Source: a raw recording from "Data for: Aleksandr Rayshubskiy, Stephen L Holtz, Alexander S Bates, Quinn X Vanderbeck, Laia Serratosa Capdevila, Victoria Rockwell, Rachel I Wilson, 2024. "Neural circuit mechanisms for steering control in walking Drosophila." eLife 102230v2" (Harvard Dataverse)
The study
The paper concerns neural circuits for steering in walking Drosophila. This deposit holds 177 two-photon trials of the central complex, from four experimental and four control flies. File labels suggest that puffs (presumably ATP) were meant to activate P-EN1 neurons through the channel P2X2 while E-PG compass neurons were imaged; this is inferred.

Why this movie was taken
It is one trial of that collection, experimental fly 19, trial 28, not chosen for its content. The living fly is inferred to be tethered on a ball; walking is not shown. Top: green is channel 1 (inferred GCaMP6f in E-PG neurons), magenta the red detector (source unknown). Bottom: green dF/F of the same field, black-red-yellow-white for 0 to 2.1, relative to each pixel's 20th percentile. The neuropil is not named; orientation and scale are unknown. 250 frames, 0.2421 s each, cover 0 to 60.5 s. Inferred puffs: 8.5, 18.6, 26.9 and 47.7 s; substance, dose and site are not recorded. Each frame averages 3 volumes of 16 planes, so depths overlap. Smoothed, no motion correction: brain movement can change dF/F.

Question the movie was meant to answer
Where is the green calcium signal over time, and does it change in place or strength around the puffs?

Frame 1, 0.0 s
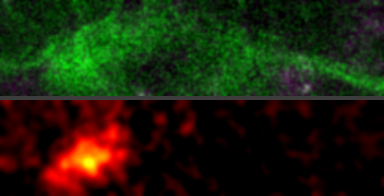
The tissue is central complex neuropil in a living fly, where the green signal, inferred to be GCaMP6f in E-PG neurons, reports calcium and so, roughly, activity. In other studies, E-PG neurons form the fly's compass. Each cell stands for a heading, and recurrent excitation balanced by broad inhibition confines activity to one "bump" that moves as the fly turns. P-EN neurons take the heading signal in the bridge and return it to the ellipsoid body shifted to neighbouring sectors, so stronger drive on one side pulls the bump around (PMC5440168). The inferred puffs, from 8.5 s, would test this by letting ATP open P2X2 channels in P-EN1 cells, which lack a natural ATP-gated drive of this kind. A moved bump would mean the compass had been reset only if the fly had not turned by the same amount, and walking is not shown.

Before any puff, the compass appears to hold a single heading. Labelled neurites form a broad arch around a dimmer core, probably the ellipsoid body seen obliquely, and calcium is high only on one flank, with dF/F strongest at its centre. The opposite flank contains labelled processes but shows almost no rise above baseline, as expected if inhibition silences cells away from the bump. One frame cannot show whether that heading is stable.

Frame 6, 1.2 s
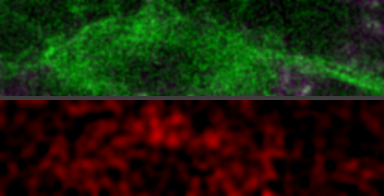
The compass network loses its compact bump with no puff yet given, so the heading signal seen at the start was not held. Calcium on the first flank weakens and stretches toward the crown of the arch by 0.2 s, partly regathers on the flank at 0.7 s, then collapses. By 1.2 s only weak, patchy dF/F remains, slightly stronger near the crown, with a faint rise reaching the previously quiet opposite flank.

The final drop takes about half a second, close to how fast GCaMP6f can report falling calcium, so drive to those E-PG cells probably fell abruptly. One reading is that the bump is moving toward the crown as the fly turns, with weaker inhibition letting the other flank rise. Another is that it is simply fading; in other studies E-PG bump amplitude is larger during faster rotation (PMC5440168), so a fly that stops turning could produce this. The tissue barely moves, and the neuropil's edge stands out mainly because the calcium behind it has fallen, so motion is an unlikely cause. No new single heading is clear yet.

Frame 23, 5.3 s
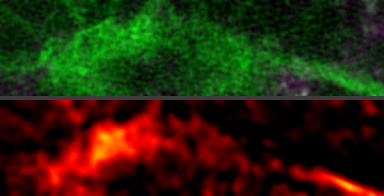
The compass network rebuilds a single bump and then shifts it, still before any puff, so this is the circuit's own behaviour. By 1.9 s E-PG calcium gathers low on the flank away from the tapering neurite bundle. It stays weak but local there until 3.9 s while the other flank is nearly silent, as expected if inhibition again favours one group of cells. The bump did not settle at the crown, so the crown signal at 1.2 s was at most a passing position.

Calcium strengthens in place by 4.6 s. At 4.8 s it drops and spreads over the crown, with a faint rise on the opposite flank, then regathers more strongly and by 5.3 s is centred further toward the crown. Inhibition probably loosened for a moment before a shifted group of cells won. The fly probably turned, with P-EN input recruiting neighbouring E-PG cells, though walking is not shown. The tissue itself slips away from the crown at 5.3 s, so simple drift would not explain the bump's direction. The thin streak along the displaced bundle is probably partly motion.

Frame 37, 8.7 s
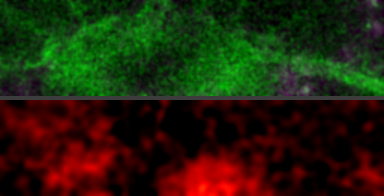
The compass network now puts its strongest activity on the opposite flank, just after the first inferred puff. Before it, the crownward bump of 5.3 s fades by 6.6 s, then E-PG calcium regathers low on the original flank at 7.0 s and peaks at 7.5 s, so that crownward shift was brief. The bump then falls to about a third of its peak by 8.0 s but recovers to a little over half by 8.5 s, so it was re-forming in its old place when the puff came.

By 8.7 s a new, moderate calcium rise sits low on the flank beside the tapering bundle, near baseline until 8.5 s, while the old site has weakened again but is not empty. Puffed P-EN1 cells probably excited E-PG cells there, as P-EN activation does in isolated brains (PMC5440168), with broad inhibition helping quiet the old bump. The crown stays dark in the frames seen, which favours a jump over a slide, though the bump could have travelled through part of the ring outside the field. The tissue outline barely moves, making gross motion an unlikely cause, but a spontaneous change remains possible.

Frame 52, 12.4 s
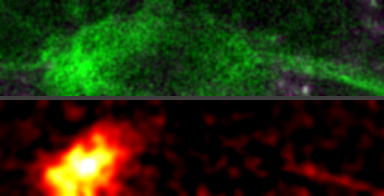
The compass network holds a bump at its new site until about 1.5 s after the puff, then returns it to the original flank. E-PG calcium beside the tapering bundle climbs from moderate at 8.7 s to very strong at 9.2 s and stays high at 10.0 s while the old site is nearly silent, as expected if broad inhibition lets one group win.

The return is unsteady. At 10.2 s both flanks are active only at their lower edges; by 10.7 s the new bump has collapsed, leaving a weak rise at the lower edge of the original flank; at 11.2 s the bundle flank is active again. By 11.7 s the original flank is strongly active, and it remains so at 12.4 s, spreading slightly toward the crown. The crown stays dark throughout, and the paired lower edges look like two ends of one bump centred in the ring's unseen part, so travel through there is more likely than a jump.

In other studies, flies turn to restore their goal heading after being rotated away from it (PMC10881393), which could explain this return, but walking is not shown. The side bundle brightens with the displaced bump, including a fine side branch faint before the puff, while the tissue shifts very little, so it probably carries E-PG calcium too, perhaps toward the gall.

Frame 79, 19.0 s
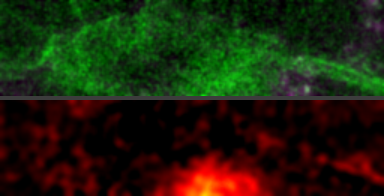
The compass network keeps its bump on the original flank for more than five seconds, then shows it near the bundle side again just after the second inferred puff. E-PG calcium weakens from its 12.4 s peak but stays centred in nearly the same place through 18.0 s, so the stored heading probably persists while its gain falls. A stretch toward the crown at 13.6 s and a faint rise on the opposite flank at 15.6 s, followed by a brief spread over the crown, all fail to take over, as expected if inhibition keeps one group dominant.

The bump is still on the original flank at 18.5 s and has only begun to weaken at 18.7 s, when the first faint rise appears low on the bundle side. By 19.0 s, about 0.4 s after the puff, the original flank is nearly silent and calcium is strong at the field's lower edge, toward the bundle flank. This repeat, with no departure beforehand, makes P-EN1 drive a likelier cause. Its low position with a dark crown fits travel through the ring's lower part or direct recruitment there. The tissue hardly moves, so motion would not swap the flanks.

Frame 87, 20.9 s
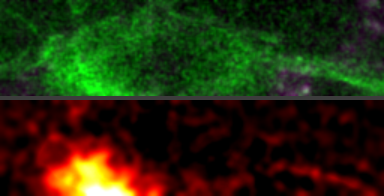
The compass network strengthens its displaced bump, then hands activity back to the original flank about two seconds after the puff, echoing the first puff's sequence. E-PG calcium toward the bundle side is at its peak by 19.4 s and still strong at 19.9 s, too long for a brief motion artefact. The side bundle and its fine branch brighten as they did after the first puff, so the same neurites probably took part. A second such excursion favours P-EN1 drive, though two cannot exclude spontaneous turns.

The return is quick. By 20.2 s the displaced bump is weaker while a separate focus appears at the lower edge of the original flank, where a faint rise was already present at 19.7 s. At 20.4 s a dim strip along the field's lower border joins the two; by 20.7 s the original flank dominates and at 20.9 s it is stronger still, brightest at its lowest part. In other studies the E-PG bump is about 100 degrees wide (PMC5440168), so one bump passing through the unseen lower ring could light both edges. Two competing peaks, settled by inhibition as puff drive wanes, would look similar. The restored bump far exceeds its level at 18.0 s, perhaps because the fly is turning back, though walking is not shown.

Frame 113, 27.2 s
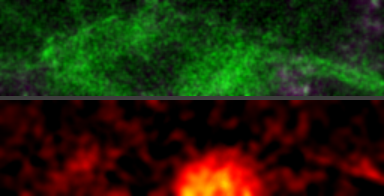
The compass network puts its bump beside the bundle flank for a third time, about 0.3 s after the third inferred puff. E-PG calcium first stays on the original flank, climbing from its lower edge to a compact, very strong peak at 23.1 s and then weakening unevenly. From 25.3 to 26.2 s the bump slips to the field's lower edge, shifted toward the ring's midline, as if starting to leave through the lower ring. The excursion does not continue: at 26.5 s calcium spreads back up the original flank, and by 26.7 to 27.0 s a weak bump is centred there again, with only a slight rise on the bundle side.

At 27.2 s the original flank is almost silent and a broad, strong rise sits low beside the bundle flank. The bump therefore still lay on its old side, at low gain, when the puff came, which makes it a cleaner displacement than the earlier slip alone would suggest. A weakly driven bump was probably easy to move. The similar landing place after three puffs supports P-EN1 drive at that site, though a coincident turn cannot be excluded. The tissue hardly moves, too little to swap the flanks.

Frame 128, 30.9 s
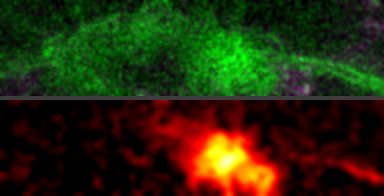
The compass network keeps its bump on the bundle flank this time, still there about four seconds after the puff, whereas the first two returned within about three. E-PG calcium is very strong at the lower edge by 27.7 s and peaks near 28.2 s, climbs the flank by 29.2 s, dips at 29.6 s and again at 30.4 s, then recovers as a compact peak that is strong again at 30.9 s. The original flank stays almost silent, so inhibition probably keeps a single winner.

Recurrent excitation among E-PG cells and their partners probably now sustains the new heading after the puff has waned. The side bundle's fine branch, bright at 27.5 to 28.4 s, has faded by 28.9 s although the bump remains, which suggests that direct puff drive is brief. The climb continues the direction expected if the bump came through the lower ring, and its weak tail at 30.9 s points toward the crown. A turn relayed by P-EN cells, or lingering puff drive, could produce it; the ring's outline moves too little to do so. The missing prompt return means that fading puff drive alone does not explain the earlier returns.

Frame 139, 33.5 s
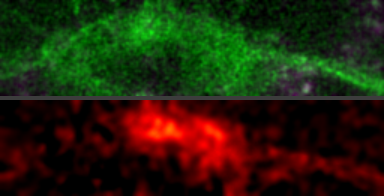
The compass network shifts its bump up the bundle flank toward the crown, more than four seconds after the third puff, so ongoing puff drive is an unlikely cause. The move is halting. E-PG calcium stretches crownward at 31.3 s, weakens, regathers lower on the flank at 32.1 s, then surges at 32.6 s, reaching the top of the dF/F scale from mid-flank almost to the crown. By 33.5 s it has dropped to a weak, broad band with two foci, the crown one slightly stronger, while the original flank stays near baseline.

Neighbouring E-PG cells probably gain activity as P-EN input shifts the bump during turning, and the surge may mark a faster turn, since bump amplitude grows with rotational speed in other studies (PMC5440168), though walking is not shown. The later fall suggests that excitation has weakened while inhibition still silences the far flank. Continuing this way would return the bump over the crown, unlike the earlier returns. Two strands of the side bundle brighten with the surge, probably carrying the same cells' calcium; tissue shifts are too small to create it.

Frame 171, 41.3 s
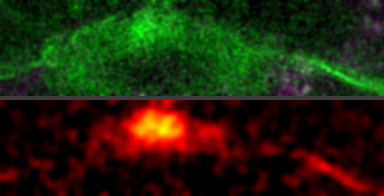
The compass network keeps its bump over the crown and upper bundle flank for nearly eight seconds with no puff, then narrows it to the crown. E-PG calcium sits mainly at the crown around 34 s, dips and leans to the flank at 35.1 to 35.3 s, builds along the whole stretch to 36.2 s, and falls to a faint band at 37.4 and 38.6 s. It returns first on the upper flank at 39 s and is very strong at the crown by 40.1 s. The bump thus comes back within the region it occupied before the fade, perhaps held by weak recurrent E-PG and P-EN activity, and then slides crownward. In other studies, bump amplitude is larger during faster rotation (PMC5440168), so a pause in turning could explain the dip.

By 41.3 s the flank focus has mostly faded while the crown stays strong. A small turn, or inhibition sharpening a broad bump, would fit. The original flank stays near baseline, so the return over the crown suggested earlier remains incomplete. The tissue slips toward the crown from about 34.9 to 36.7 s, so the small changes of place in that stretch are uncertain. A single strand of the side bundle brightens with the crown bump after the tissue has settled, so it probably reports those cells' calcium rather than motion.

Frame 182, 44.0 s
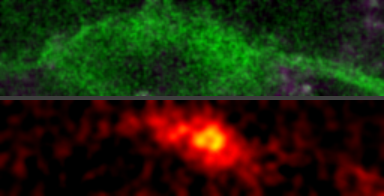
The compass network holds its bump on the crown for about two seconds, then sends it back down the bundle flank, with no puff since 26.9 s. E-PG calcium stays centred on the crown from 41.3 to 43.5 s, varying in strength and briefly leaning toward the original flank at 42.3 s. By 44.0 s its peak is on the upper bundle flank, with a weaker tail back to the crown. The return over the crown suggested at 33.5 s has therefore reversed rather than continued.

Most of the move takes about half a second. The tail joins old and new sites, favouring a slide between neighbouring E-PG cells, probably driven by P-EN input as the fly turns, though it may partly be lingering GCaMP6f signal. The arch's outline barely shifts. The side-bundle strand that was bright with the crown bump becomes less distinct as the bump leaves the crown, as expected if it carries those cells' calcium.

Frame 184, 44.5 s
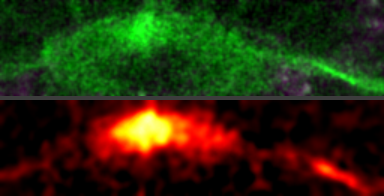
The compass network swings its bump back to the crown within half a second and drives it hard, more than three seconds before the next inferred puff, so the puff cannot be the cause. At 44.2 s E-PG calcium forms a band with nearly equal foci on the crown and upper bundle flank. By 44.5 s the crown nears the top of the dF/F scale and its activity reaches a little toward the original flank, while the bundle flank keeps only a weaker tail.

The move down the bundle flank reported at 44.0 s was therefore a brief excursion. Neighbouring E-PG cells probably traded dominance as P-EN input reversed with a quick turn, the surge perhaps marking its speed, though walking is not shown. The tail may be partly lingering GCaMP6f signal.

The same side-bundle strand that brightened with the crown bump near 40 s lights up again, so crown E-PG cells probably send their output along it. The tissue does not shift, and the flank falls as the crown rises, both of which argue against a change of focus.

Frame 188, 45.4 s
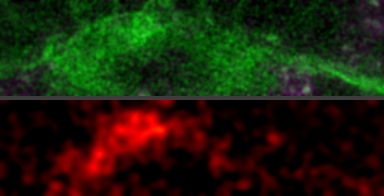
The compass network first concentrates its bump on the crown and then lets it collapse, more than two seconds before the next inferred puff. E-PG calcium tops the dF/F scale at the crown at 44.7 s and stays very strong at 44.9 s, while the tail on the bundle flank fades to almost nothing. Inhibition from the winning crown cells probably silenced that flank, with the last of its signal being slow GCaMP6f decay.

The crown then falls to moderate at 45.2 s and weak at 45.4 s, so drive to these cells probably dropped abruptly, perhaps as a turn ended, though walking is not shown. The remaining activity still centres on the crown but now reaches part way down the original flank. That could be the start of a shift or just a faint, loosely held heading.

The side-bundle strand fades together with the crown, as it would if both report the same cells. The tissue does not shift measurably, so the fall is probably a real loss of activity.

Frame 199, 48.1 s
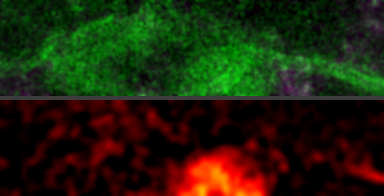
The compass network drops its weak bump and builds a strong one low beside the bundle flank, about 0.4 s after the fourth inferred puff. From 45.4 to 47.6 s, E-PG calcium forms a loose band from the crown down the original flank, its strongest point wavering between the two. The spread at 45.4 s was therefore more than a passing change. Weak recurrent excitation probably held that heading poorly, making it easy to displace.

The band is still in place at 47.9 s with the bundle flank near baseline; by 48.1 s the bundle flank dominates and the band has almost gone, as expected if broad inhibition silences the loser. As at the earlier puffs, the old bump was still on its own side just before the switch. A similar landing site from a more crownward start suggests P-EN1 drive imposes a preferred position, not a fixed shift. A jump or fast passage through the unseen lower ring remains possible, as does a coincident turn. The tissue shifts too little to explain this rise.

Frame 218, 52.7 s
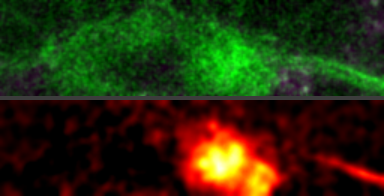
The compass network keeps its bump on the bundle flank for about three seconds after the fourth puff, nearly loses it, then regains it on the same side, so a prompt return is not the rule. E-PG calcium tops the dF/F scale at the lower edge by 48.8 s, weakens by 49.6 s and sits further up the flank at 50.5 s. Puffed P-EN1 cells probably drove the early peak, with the climb reflecting a turn or waning puff drive. The side bundle's outer strand and fine branch brighten strongly at 48.4 to 49.6 s, as after the other puffs, and fade by 50.5 s, so direct drive to those neurites was probably brief.

By 51.3 s the bump has collapsed to weak patches low on both flanks, about equally strong, so no single heading is clear. By 52.7 s calcium surges on the bundle side, with a second focus lower and further out, while the original flank is nearly silent. Weak recurrent activity may have kept the heading, with returning excitation letting inhibition restore one winner, perhaps as walking resumed; a new turn could also have put it there.

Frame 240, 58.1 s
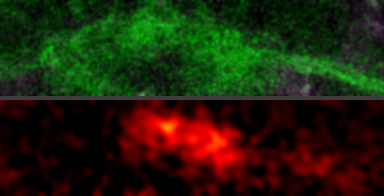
The compass network lets its displaced bump weaken, then spreads it up the bundle flank to the crown, ten seconds after the fourth puff and so probably without direct puff drive. E-PG calcium dips and sinks toward the lower edge at 53.7 s, when the lower edge of the original flank also rises faintly, as if the bump briefly leaned into the ring's unseen part. It surges again by 54.2 s, reaches mid-flank by 54.4 s with a faint tail to the crown, then collapses by 55.4 s. A weak band persists for about two seconds, still strongest on the flank, so the heading probably survives at low gain, perhaps while the fly pauses.

At 57.6 s the bump regathers at mid-flank, and by 58.1 s it has moved to nearly equal foci on the crown and upper flank, with the lower flank quieter. P-EN input during a turn probably recruited crownward cells; weak inhibition broadening the bump is an alternative. This resembles the slow climb after the third puff, and partly approaches the pre-puff position, but the original flank is near baseline again, so the return is incomplete. The tissue hardly moves, so these swings are probably neural.

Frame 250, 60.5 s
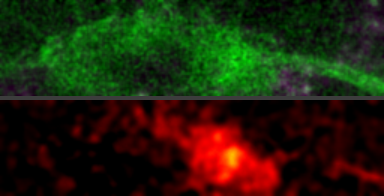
The compass network ends the trial with its bump back on the bundle flank, almost 13 seconds after the fourth puff, so the approach to the crown at 58.1 s was not the start of a full return. E-PG calcium first falls to a faint band across crown and upper flank by 58.8 s, stays there through 59.3 s, then partly recovers by 59.8 s with the crown slightly stronger. The heading thus probably survives another drop in gain.

The move itself is fast. By 60.0 s the upper flank dominates with a tail to the crown, and by 60.5 s the peak is at mid-flank and the crown has faded. This continuous path favours a slide between neighbouring E-PG cells, probably driven by P-EN input as the fly turns and begins walking again, though walking is not shown. The original flank stays near baseline, as expected if inhibition keeps one winner. A thin streak reappears along the side bundle, which fits these cells' calcium, and tissue motion is too small to explain the opposite changes at crown and flank.

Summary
E-PG neurons form the fly's compass. In other studies, recurrent excitation and broad inhibition confine their activity to one bump, which P-EN input moves as the fly turns (PMC5440168). Here E-PG calcium mostly occupied one region of an arch, probably part of the ellipsoid body.

The bump began on the flank away from the bundle and was already unsteady, collapsing at 1.2 s and leaning crownward at 5.3 s. Within about half a second of the puffs at 8.5, 18.6, 26.9 and 47.7 s, calcium rose low beside the bundle flank while the old bump was silenced. It was back on the original flank by 11.7 s and 20.7 s after the first two puffs, probably through the ring's unseen lower part. After the third, the bump climbed the bundle flank and reached the crown by 41.3 s, wavered, and was a weak band from crown to original flank by 45.4 s. After the fourth it stayed mainly between bundle flank and crown, nearly vanishing at 51.3 s and ending on that flank at 60.5 s. P-EN1 drive probably displaced it, while turns may explain the other moves.

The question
The movie answers where the calcium signal was clearly, for the imaged part of the arch. It also shows that place and strength changed right after all four puffs. Mean dF/F low on the bundle flank rose from about 0.2 or less to 1.2 to 1.7, and its fastest half-second rises all followed puffs. Each time the old bump was still on its own side just before the switch, although before the third puff it had briefly slipped to the lower edge and come back. Position is the firmest result, because one flank rose as the other fell. Motion is a minor concern: the tissue slipped clearly only near 5.3 s and from 34.9 to 36.7 s, and landmarks on the second detector stayed steady through the puffs. The highest peaks exceed the display scale, so their size is underestimated.

Cause is likely but not proved. In another experimental fly, all five puffs were followed by a strong rise on one flank, whereas in one trial of a control fly without the P-EN1 driver no such puff-locked switch appeared. However, with no puff this same fly's bump also settled on the bundle flank in another trial, and large spontaneous changes occurred here at 1.2, 44.0 and 60.0 s. Walking and puff delivery are not shown.

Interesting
First, all four puffs were followed by activity at a similar site, although the fourth started with a more crownward band. P-EN1 drive may impose a preferred heading rather than a fixed shift. Confidence is moderate. Puffing at many starting positions with the whole ring imaged would test it.

Second, the side bundle seems to carry the compass signal. An outer strand brightened with the low bundle flank and an inner one with the crown, and a fine branch brightened strongly after each puff and faded within about two to three seconds. E-PG cells project to the gall, where P-EN activation evokes calcium (PMC5440168), so these may be E-PG neurites. Confidence is moderate for calcium, low for identity. Tracing single labelled cells would test it.

Third, the bump nearly faded at 37.4 to 38.6 s and returned within the same region by 40.1 s, first on the upper flank and then at the crown. Weak recurrent activity may store heading while gain falls, perhaps during pauses. I am moderately sure of the recovery, less of the cause. Ball tracking would test it.

Fourth, the bump returned within about three seconds after the first two puffs but not the last two. The fly may have stopped correcting toward its goal, or changed it. Confidence is low. Walking records and imaging of goal-encoding neurons across repeated puffs would test this.

